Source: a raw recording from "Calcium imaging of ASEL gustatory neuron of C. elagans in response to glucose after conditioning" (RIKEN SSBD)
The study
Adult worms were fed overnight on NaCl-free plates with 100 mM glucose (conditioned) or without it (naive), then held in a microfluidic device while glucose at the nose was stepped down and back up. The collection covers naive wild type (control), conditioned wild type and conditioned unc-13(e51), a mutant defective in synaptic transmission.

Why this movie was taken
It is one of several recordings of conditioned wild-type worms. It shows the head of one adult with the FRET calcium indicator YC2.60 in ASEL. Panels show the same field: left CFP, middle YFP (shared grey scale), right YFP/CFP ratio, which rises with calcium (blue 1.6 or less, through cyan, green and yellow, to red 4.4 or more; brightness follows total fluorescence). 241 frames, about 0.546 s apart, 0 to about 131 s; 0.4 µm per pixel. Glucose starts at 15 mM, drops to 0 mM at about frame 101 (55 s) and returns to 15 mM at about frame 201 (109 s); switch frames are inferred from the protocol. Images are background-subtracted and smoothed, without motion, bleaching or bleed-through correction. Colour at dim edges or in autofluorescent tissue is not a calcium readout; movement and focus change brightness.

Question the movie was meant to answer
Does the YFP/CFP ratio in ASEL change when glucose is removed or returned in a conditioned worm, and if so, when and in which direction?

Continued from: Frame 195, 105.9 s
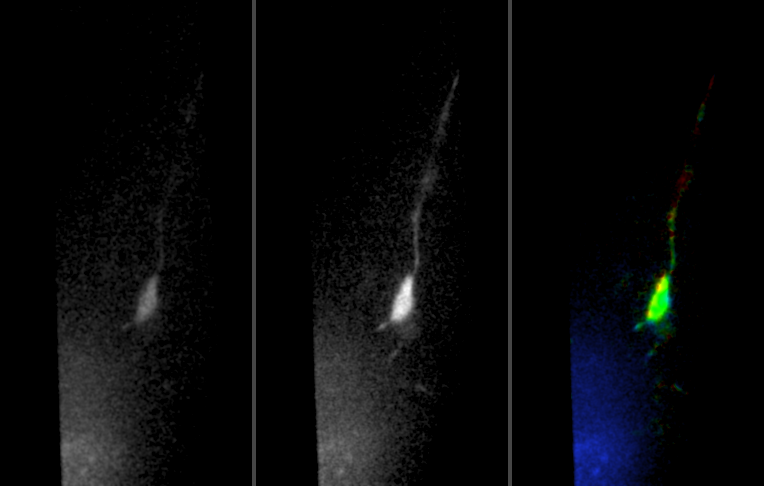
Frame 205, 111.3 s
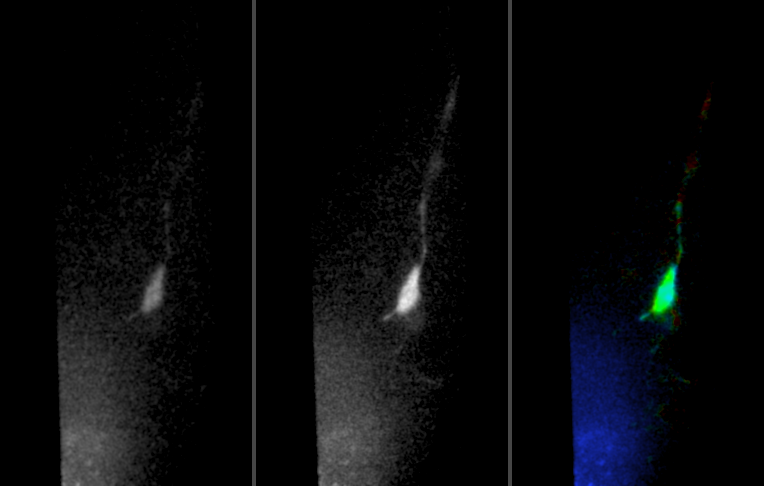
ASEL makes one more calcium bout around glucose return, but it begins too early to be an ON response. The soma's ratio falls from about 3.1 to 2.6 by 107.5 s, recovers to about 3.2 by 108.6 s, and peaks near 3.5 at 109.1 s, the inferred switch frame itself. It is already down to about 3.2 at 109.7 s and about 2.7 by 111.3 s.

CFP dims during the rise while YFP brightens and the cell slips slightly back from the nose, so renewed calcium entry is likely; pumps and exchangers would then bring calcium down. The soma shifts toward the nose during the fall, so movement may contribute there.

This peak is smaller than the recent 3.7 to 3.9 and only matches the upper pre-step range. Returning glucose may have cut the bout short, but falls at a similar pace occurred without glucose, so the decline may run at the speed of clearance and YC2.60's release in both cases. About 2 s after return, neither activation nor suppression is established, and the switch time itself is uncertain; whether further bouts follow is the better test.

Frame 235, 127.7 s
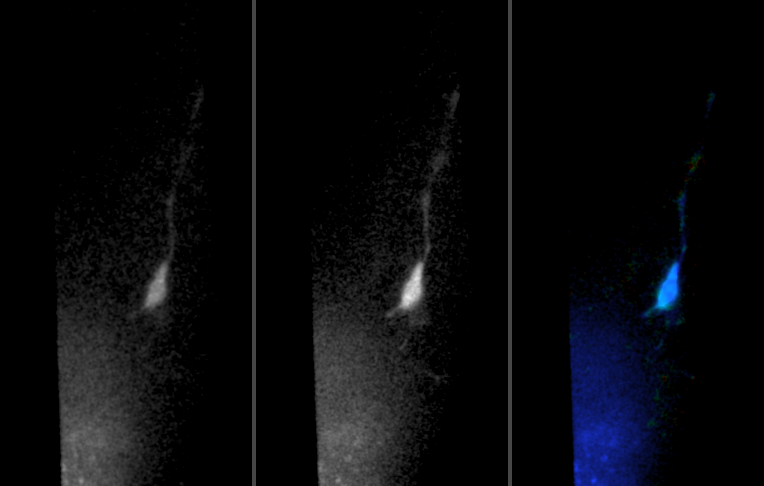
ASEL goes quiet after glucose returns, the best evidence yet that glucose suppresses its calcium. The soma's ratio falls from about 2.7 to 2.1 at 114.1 s and just below 2 by 116.8 s, then stays between about 1.9 and 2.1 through 127.7 s, about 18 s after the inferred return. The drop at 111.3 s now looks like the start of this suppression rather than just another trough, because no rebound follows, whereas the recent bouts were separated by only about 4 to 8 s.

CFP brightens and YFP dims somewhat while the soma moves little, so reduced FRET from a real calcium fall fits better than focus or motion. Calcium entry has probably dropped, through closing channels or lost excitatory input, letting pumps lower calcium. No bout appears at any point in this interval.

The level lies below the earlier floor of about 2.2, also in 15 mM glucose, suggesting undershoot. Bleaching could contribute to the offset, but the soma's YFP is no dimmer than in the first minute, and both channels are brighter, so the movie gives no direct sign of it. Together with the rise at removal, this supports an OFF-type response, but one trial cannot exclude a spontaneous change of state.

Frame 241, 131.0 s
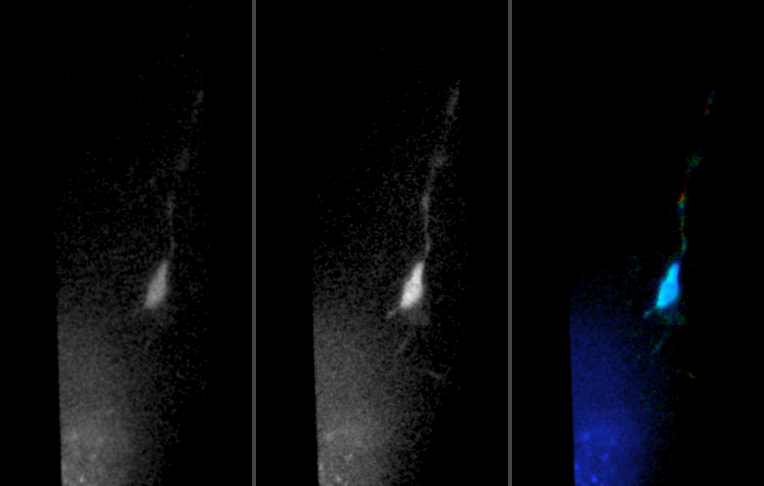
ASEL stays quiet to the end of the recording, with only a slight upward creep in calcium about 22 s after the inferred glucose return. The soma's ratio rises steadily from about 1.9 at 127.7 s to about 2.1 by 131.0 s. The cell barely moves, while CFP dims by a few percent and YFP brightens slightly, so a small recovery in calcium entry is plausible. The creep exceeds the frame-to-frame flicker, but it is hardly larger than a brief hump near 122 s that faded again. If it is real, the creep makes bleaching a less sufficient explanation for the low level, and it might mark the start of recovery from undershoot. The ratio remains just below the floor of the first 15 mM period.

In this conditioned worm, calcium rose within about 1 s of glucose removal, stayed elevated in bouts, and fell after glucose returned, an OFF-type pattern. One unrepeated trial with a wandering baseline cannot show that conditioning caused it, or whether ASEL senses glucose directly or through synaptic input; naive and unc-13 worms are needed for comparison.

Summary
ASEL turns chemical changes at the nose into electrical drive, so calcium enters while pumps and exchangers remove it; YC2.60 reports the balance, with some lag. In 15 mM glucose (0 to 55 s), the soma's ratio wandered between about 2.2 and 3.5. CFP and YFP changed in opposite directions during these swings, so much of the wandering was probably real calcium activity. The ratio began to climb at 54.6 s, the inferred removal, and exceeded 4 by 56.2 s while CFP dimmed, YFP brightened and the cell barely moved, so calcium entry probably increased. It fell to about 3 by 65.5 s, rose again from 68.2 s and stayed high for about 23 s, near 4 until 84 s, with a partial dip to 3.5 near 86 to 87 s. After it fell to about 2.6 by 94.5 s, shorter bouts peaked near 96.6 and 104.8 s, with troughs of 2.3 to 2.6. A smaller bout peaked near 3.5 just as glucose returned at about 109 s and then collapsed. Calcium stayed low, at about 1.9 to 2.1, from 114.1 to 131.0 s. The pattern is OFF-type: more activity without glucose and quiet after its return.

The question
Answered for direction and timing in this worm. The ratio rose at glucose removal, from about 2.6 at 54.0 s to above 4 at 56.2 s (frames 100 to 104), and fell after return, from about 3.5 at 109.1 s to about 2.1 at 114.1 s and just below 2 at 116.8 s (frames 201 to 215). This movie alone leaves some doubt about cause, because baseline wandered and equally fast falls occurred before return; what set the return apart was the absence of any rebound. Five other recordings in the collection (two conditioned wild type, two naive wild type, one conditioned unc-13) show a rise at the same step and a low level after return, which makes coincidence unlikely. The two naive worms responded too, so conditioning is not required for an OFF response, and so did the unc-13 worm, so UNC-13-dependent synaptic transmission is probably not required either. How conditioning changes its size or shape needs the full set.

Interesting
1. ASEL's activity without glucose shifted from a long elevation of about 23 s to shorter bouts. This could mean adaptation, intrinsic repetitive depolarization or network input. I am confident of the bouts, not of any rhythm. Similar repeated peaks appear in the one unc-13 recording examined, and ASEL can depolarize regeneratively through the EGL-19 calcium channel in response to salt (PMC6401061), so an intrinsic origin is plausible. Longer glucose-free recordings, and reduced EGL-19 in ASEL, would test this.

2. After glucose returned, the ratio fell slightly below its earlier floor in the same concentration. ASEL may be hyperpolarized or lose tonic excitation, leaving an after-effect of deprivation. YFP in this soma ended no dimmer than it began, so bleaching is not evident, but brighter imaging of the cell could mask it. Confidence is moderate to low. The three other conditioned or naive wild-type worms with a raised average before the step also ended below that average, but one naive worm had already reached a similar low before removal. Longer recordings, unstimulated bleaching controls and varied deprivation times would help.

3. Before removal, the ratio tended to be higher when the soma lay closer to the nose. Head movement and ASEL activity might be linked, but tilt could contribute, some rises came before or without the shift, and the link later reversed. Confidence is low. Paralysed worms and a calcium-insensitive FRET control would separate these possibilities.

